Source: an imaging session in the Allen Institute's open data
# A tug of war in motor cortex: what is left when the shared signal cancels

This session is filed as the conditioning of a single neuron, but no single neuron was in charge. The activity of 239 cells in a mouse's motor cortex moved a water port, with roughly half of them speeding it up and the other half holding it back. The most widespread event in the circuit, a wave of activity at the start of each trial, therefore counted for almost nothing on average, because it lifted both sides equally. A few strongly active cells had an outsized say, among them one that fired around the onset of licking and one whose long bursts held the port back for seconds.

The mouse was rewarded on 95% of trials, yet its resting activity would probably have moved the port about as quickly. The session shows little about mastery of an interface. It shows a good deal about how superficial motor cortex divides its activity between a common signal and individual cells, and about what remains when the animal loses interest.

## The circuit and the task

Layer 2/3 of motor cortex is a recurrent network that combines sensory and other long-range input and passes the result to the deeper output layers. A brain–computer interface lets an experimenter decide which of its neurons matter. In the usual version of this task, one neuron moves the port. Mice raise that neuron's activity within tens of trials, while most of its neighbours change little (Daie and colleagues, 2026, bioRxiv preprint).

Here, excitatory neurons in a ten-month-old female mouse carried the calcium indicator jGCaMP8s. They were imaged about 19 times a second, 125 µm deep in primary motor cortex. Activity is given as ΔF/F, the percentage rise in fluorescence over baseline. Each "cell" is an outline drawn on the live image, so it also collects light from the surrounding axons and dendrites, the neuropil. Clear transients of their own appeared in 184 of the 239.

Each trial began with the port withdrawing, followed 0.18 s later by a tone. Neural activity then had 10 s to bring the port 6 mm forward, where a lick released water. Licks registered only when the tongue touched the port. The recording comprises about two minutes of rest, a short block of 12 trials and a main block of 161 trials lasting 22 minutes. Numbers refer to the main block, and descriptions of cell responses to its first 130 trials, when the mouse was drinking eagerly, unless stated otherwise. All measurements come from this one session, and the mouse's earlier training is unknown.

## 1. Two opposed pools moved the port

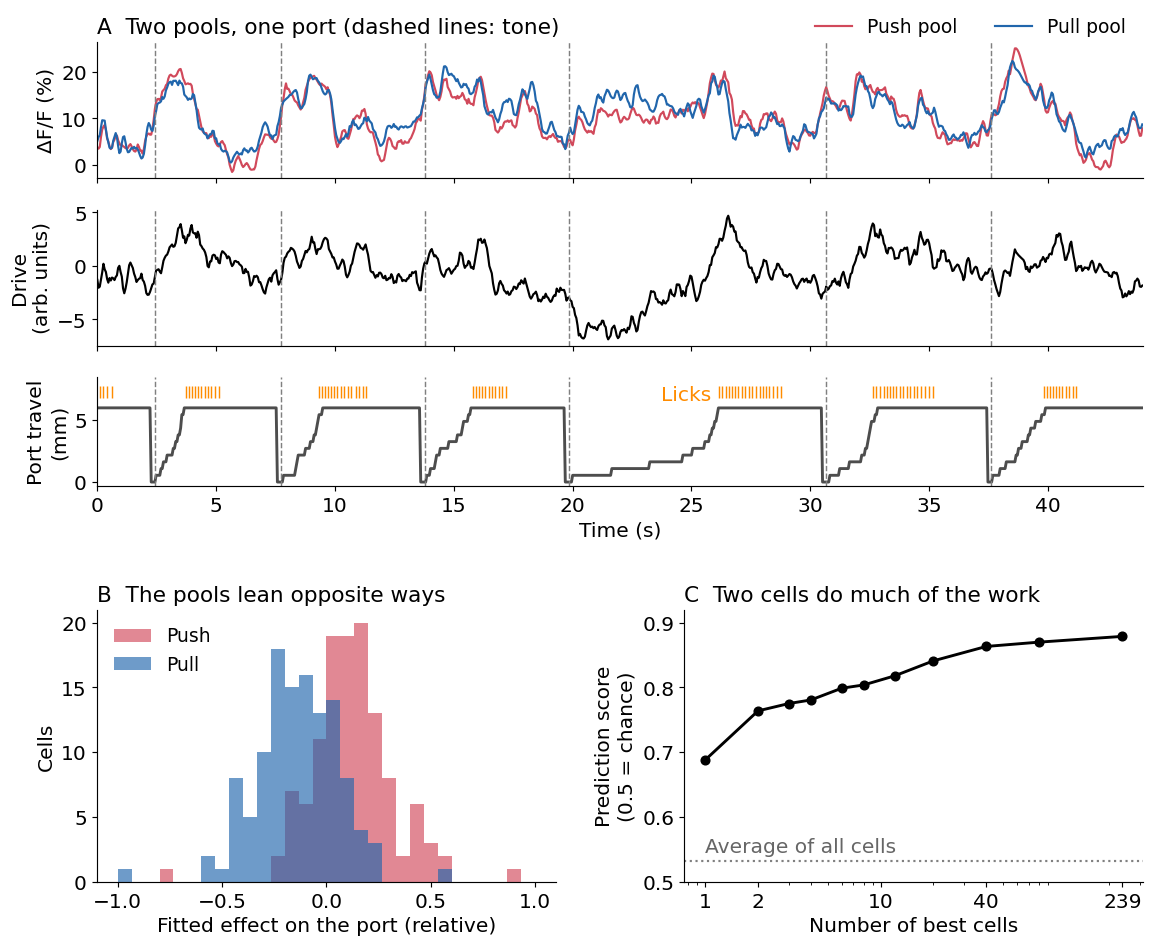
The rule linking cells to the port was not saved, but much of it can be recovered from the rig's output. Cells taken alternately from the experimenter's list formed a "push" pool of 120 and a "pull" pool of 119. Pull cells slowed the port; they never reversed it. The estimated effect of 182 of the 239 cells had the sign that this alternation predicts (panel B). The net signal, called the drive here, reached the port's controller about 66 ms after each image began.

A simple score measures how well activity predicted the moments when the rig's signal was above threshold, with 0.5 for chance and 1 for perfect. The average of all cells scored only 0.53. Push minus pull scored 0.74, whereas none of 1,000 random divisions exceeded 0.66. Giving each cell its own weight raised the score to 0.88 on held-out stretches, and the same weights scored 0.90 in the separate short block. The recovered rule is good but incomplete.

Influence was very uneven (panel C). The best single cell scored 0.69, and adding one pull cell gave 0.76. Twelve cells reached 0.82 and forty reached 0.86. One likely reason is that the rule favoured some cells: the best two carried three to five times the typical estimated weight. Another is that a subtraction removes whatever cells share and leaves the large, individual transients of the most active ones. It also leaves measurement noise: frame-to-frame flicker made up about 23% of the variance of the drive.

## 2. The trial-start wave cancelled itself

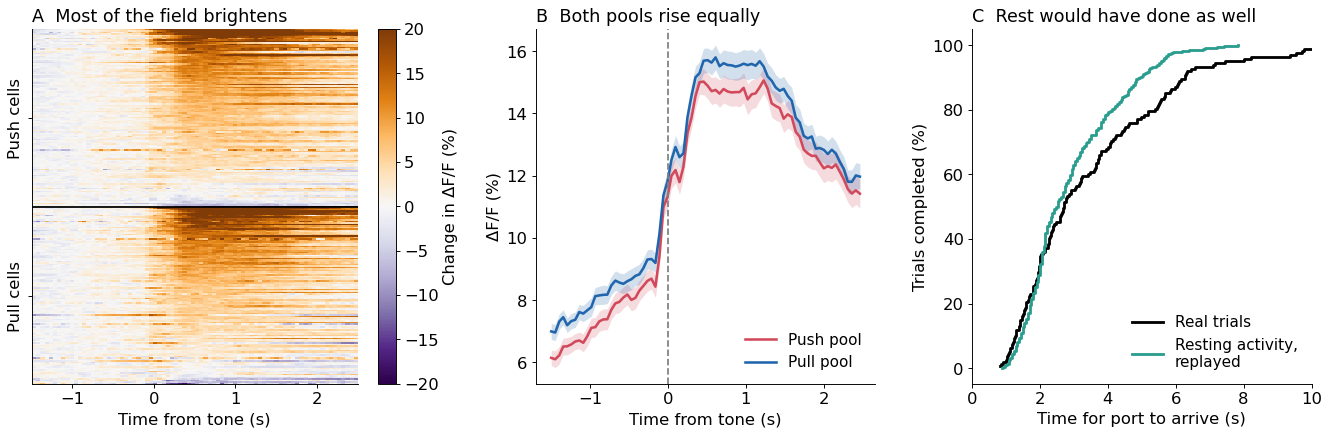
At the start of a trial, 189 of the 239 cells brightened and only 10 dimmed, compared with randomly shifted start times. After creeping up through the pause between trials, the field jumped about 0.1 s after the port withdrew, before the tone had sounded. A second rise followed 0.2 to 0.4 s after the tone. Over the first second the average gain was 7.2% ΔF/F, and two exceptional cells gained 44% and 47%.

The wave made no distinction between the pools. It included 97 push cells and 92 pull cells, and the pools gained 7.2% and 7.1%. Through the session their averages correlated at 0.92. About 96% of the push delivered by the wave was offset by pull, and the average change in drive was indistinguishable from zero. On 59 of 129 trials, the drive actually fell after the tone.

The wave did not last through drinking. Two seconds after reward, with the mouse still averaging about four licks a second, the field average had dropped from 15.5% to 6.1%, and 196 cells had dimmed. This patch of cortex was thus more active while the mouse awaited the port than during sustained licking.

Much of the wave is probably neuropil. The 26 outlines with the weakest transients of their own gained 7.3%, as much as the 117 with the clearest ones (6.3%). The figure of 189 is therefore an upper limit on the number of neurons that fired. Brain motion, logged only about once a second, tracked roughly a third of the variance of the field average, although the brain's main shift came at reward and not at the start of the trial. A plausible source of the wave is a broad input related to alerting or a change of posture. Movement signals are known to be widespread in the mouse brain and stronger in motor regions (Wang and colleagues, 2025, Nature Neuroscience).

## 3. Resting activity was enough to succeed

The port arrived on 159 of 161 trials, after a median of 2.7 s. That looks like skill, but the threshold was low. Played through the recovered rule, the activity recorded at rest before the task would have delivered the port in a median of 2.5 s, and always within the time limit (panel C above). The same replay reproduces the real trials well, giving a median of 2.7 s and a rank correlation of 0.95 with their durations.

The estimate is rough, at about 2 s for the first minute of rest and 3 s for the second, but a direct observation agrees with it. Late in the session the mouse ignored the port entirely on five trials. On those trials it had still arrived, in 1.1 to 2.9 s.

The rig itself also helped. Even with the signal below threshold, the port crept forward by about half a millimetre every 1.6 s, enough to cover more than half the distance within the time limit. Ordinary fluctuations and noise evidently crossed the threshold often enough to do the rest. The circuit could gain a second or two by changing its activity, but it could hardly gain a higher success rate.

## 4. Three cells marked the difference between fast and slow trials

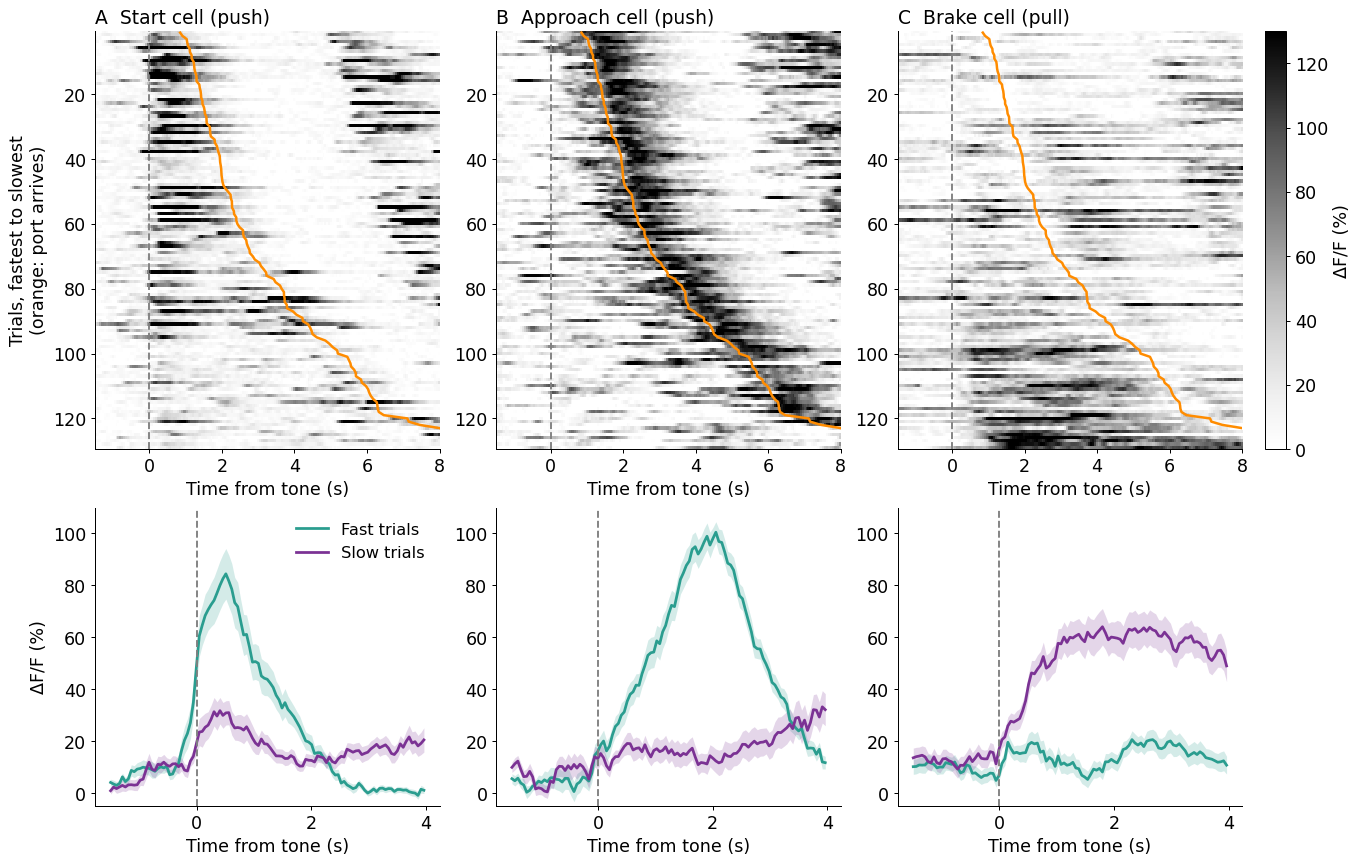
Arrival times ranged from 0.8 s to beyond the 10 s limit. Slow trials were not trials on which the cortex failed to respond. The start wave was only modestly smaller on the 42 trials longer than 4 s than on the 45 shorter than 2 s (6.7% against 8.8%). Several individual cells differed far more. Three of them, named here for their behaviour, together supplied about half of the difference in drive.

The "start cell", in the push pool, gave a sharp burst as the port withdrew. Around one second after the tone it averaged 55% on fast trials and 22% on slow ones.

The "approach cell", also in the push pool, was tied to the end of the trial, however late that came. It began to climb about 1.2 s before the port arrived and peaked at 111% some 0.4 s afterwards. In the final second it alone supplied over half of the drive's rise above its pre-trial level. The mouse was often licking before the journey was over: on 70 of 128 trials its tongue met the port before it had fully arrived.

The "brake cell", an excitatory neuron that happened to be in the pull pool, did the opposite. On slow trials it rose after the tone and stayed up for seconds, averaging 54% at one second against 13% on fast trials. It exceeded 40% on 46 of 129 trials, and these took a median of 4.5 s against 2.0 s for the rest. It was not the whole cause: holding it at its pre-trial level in the replay shortened slow trials only from 5.3 to 4.1 s.

Because these cells moved the port, some relation to trial length is guaranteed, as is some rise in a push cell just before arrival. Their different time courses are not. When the brake cell was strongly active in the first second, the approach cell was weak (correlation −0.42 across trials), whereas the brake and start cells were unrelated (−0.05). The task may create part of this rivalry, since a stalled port postpones licking. It weakened to −0.30 after allowing for trial length, and it was absent between trials and at rest.

One guess is that the brake and approach cells belong to two different actions, such as holding a posture and starting to lick. The approach cell could then close a positive feedback loop: the port nears, the mouse reaches for it, the cell fires and the port comes faster. No video was available to test this.

Measured brain motion explained about 3% of the brake cell's variance and 8% of the start cell's. It tracked about half of the approach cell's, because the brain shifted some 2 µm around each reward, so part of that signal may be artefact. A pure artefact seems unlikely. The cell doubled in brightness while the typical outline changed by about 3%, and late in the session its response grew by more than a third while the shift stayed the same size.

## 5. The circuit's own groups cut across the pools

On a timescale of a quarter of a second, pairs of cells correlated at 0.125 on average, whether they were in the same pool or in opposite pools. One common fluctuation accounted for 17% of the variance during the task and 9% at rest, and the next largest pattern in the task accounted for 4%. Nothing suggests that the network had organised itself into the two teams the interface defined.

Beneath the common signal there was a small natural group. Eleven cells fluctuated with the approach cell, at a mean correlation of 0.38 once the common signal was set aside, and they too rose around the port's arrival. Four pushed and seven pulled, so the group partly worked against itself. At rest the same correlations averaged 0.01, and the approach cell was nearly silent. The group probably reflects an input shared during the act of collecting water, although allowing for brain motion lowers the correlation to 0.25.

This structure sets how many cells a reader of the circuit would need. The start of a trial was visible almost everywhere, neuropil included. One randomly chosen cell distinguished it from the preceding pause with 67% accuracy on held-out trials, five cells with 81% and all cells with 91%, where chance is 50%. The field average alone gave 87%.

Telling the start of a trial from the start of drinking depended more on which cells were bright. The field average gave 76%, ten random cells 84%, fifty 93% and all cells 99%. The approach cell alone gave 93%. The common signal mostly announced that something was happening, and the pattern across cells specified what. Not all of that pattern need be neural, since the brain's displacement by itself separated the two moments with 88% accuracy.

## 6. Trials sped up, but learning is not the only explanation

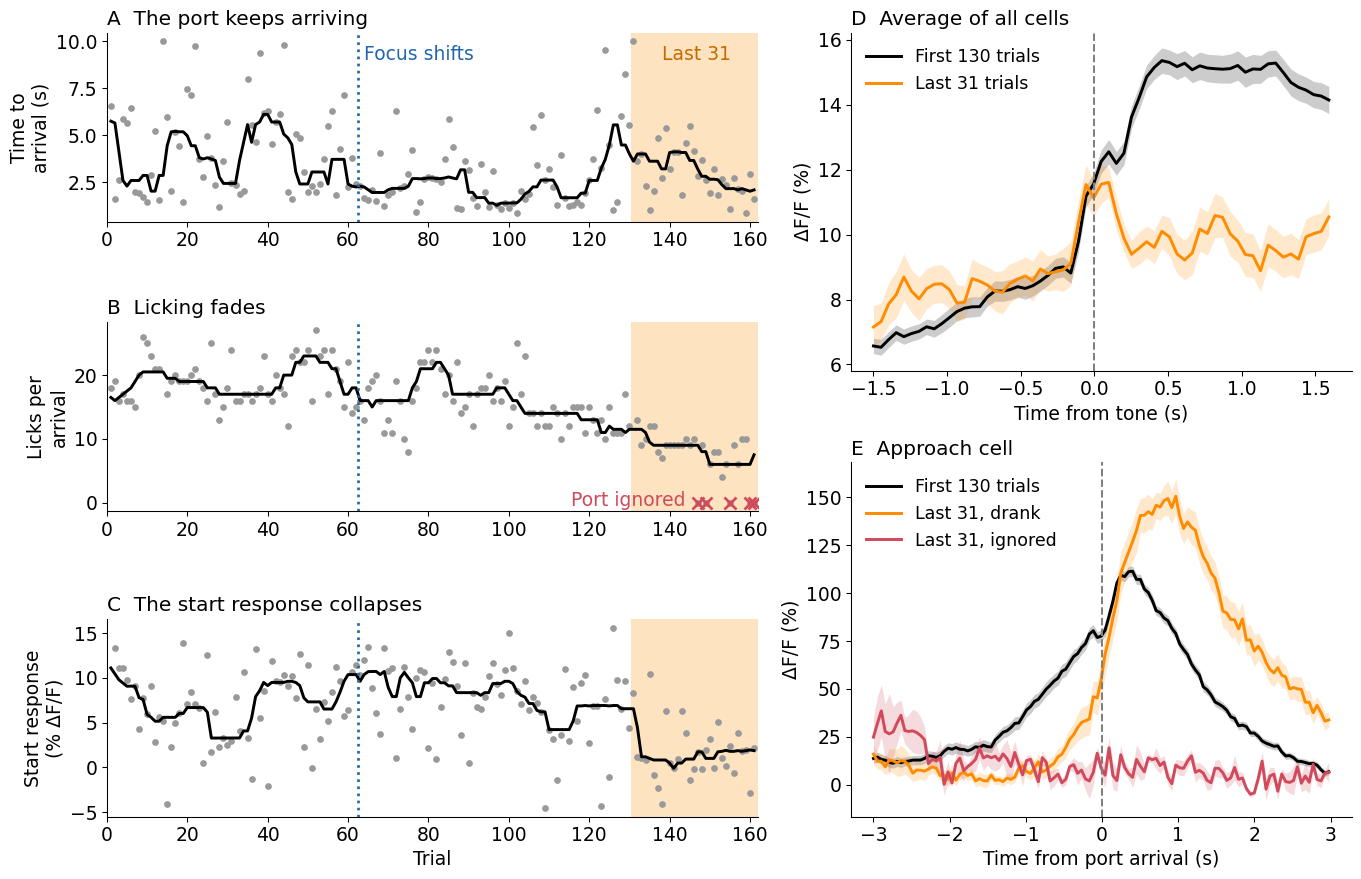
The median arrival time fell from 4.0 s in the first 60 trials to 2.3 s in the next 70 (panel A). Some of the accompanying changes look like learning. The start cell's response doubled, from 28% to 57%, and the approach cell's early response grew from 9% to 22%. The net effect of trial onset on the drive switched from slightly negative to slightly positive. The rig's own output rose by about 40% in the first second of the trial, while its output between trials did not change.

Other observations argue against it. Push cells as a whole gained no more than pull cells. The most responsive pull cell grew nearly as much as the start cell, from 33% to 59%. The brake cell came on no less often, on 32% of trials before and 39% after. The short opening block had already been fast, with a median of 2.5 s, and trials 121 to 130 were slow again, at 5.0 s.

Most awkwardly, the focal plane shifted by about 4 µm within three trials of the point where performance changed most. A small change in focus alters how much each cell contributes, and a difference between two large sums is sensitive to that. The field also brightened by 26% over the block. Selective strengthening of a few cells would fit the sparse learning reported by Daie and colleagues, but this session cannot separate it from optics.

A briefer kind of history was clearer. A trial that followed a faster-than-median one took 2.1 s, against 3.7 s after a slower one. With the session's slow trends removed, consecutive durations still correlated at 0.27 (p < 0.001 against shuffles of neighbouring trials). Two trials apart, the correlation was zero. Leftover drive before the tone was weakly related to duration (−0.22), but neither it nor the brake cell accounted for the link, and the pattern across cells just before the tone did not predict a fast or slow trial (52% correct). The carry-over may lie in the animal's posture or readiness, outside the cells recorded.

## 7. As interest faded, the start wave collapsed and licking came later

In the last 31 trials the mouse seemed to be losing its thirst. Licks per arrival fell from 17 to 9, and the delay from arrival to the rewarded lick grew from 0.08 to 0.23 s. The tongue met the port early on only one of the 25 rewarded trials. All five ignored ports came in the last 15 trials. The median arrival time stayed at 2.7 s.

Licking declined gradually, but the start wave dropped abruptly, averaging 1.7% against 7.2% earlier (panels B and C). Its two parts had different fates (panel D). The first rise, which followed the port's withdrawal, largely survived, at 3.1% against 4.4% earlier. The sustained second rise fell from 7.7% to 1.6%. The brain also slid about 5 µm sideways over these trials, perhaps as posture changed. The imaging had not simply deteriorated, however, since the field was almost as active at the moment of reward as before (14.9% against 15.9%).

The approach cell changed its timing along with the tongue (panel E). Earlier it had reached half its peak 0.48 s before the port arrived. Now it did so 0.04 s after arrival, and it peaked higher, at 151%. Its rise still led the tongue's first contact, by about 0.2 s in place of 0.5 s, and in both periods it peaked 0.4 s after that contact. On all 25 late trials when the mouse drank, it averaged at least 76% after arrival. On the five trials when the mouse ignored the port, it stayed between 6% and 13%.

Those five trials are few but informative. The port made the same journey and the cell did not respond, so its signal goes with the act of collecting the water, and a nearby port is not enough to evoke it. A cell that had helped to fetch the port now fired mostly after its arrival, probably because the mouse no longer licked in advance.

Mice are known to move between engaged and disengaged states that last minutes and track arousal and movement (Hulsey and colleagues, 2024, Cell Reports). The likeliest reading here is that the first part of the start wave is a fairly automatic response to the moving port, or a jolt of the brain too brief to be logged, while the second reflects the animal's readiness to act or the movements that go with it. Satiety is a guess, since neither pupil nor body was measured. Whatever the cause, the circuit lost most of its response at the start of the trial and the port kept arriving on time.

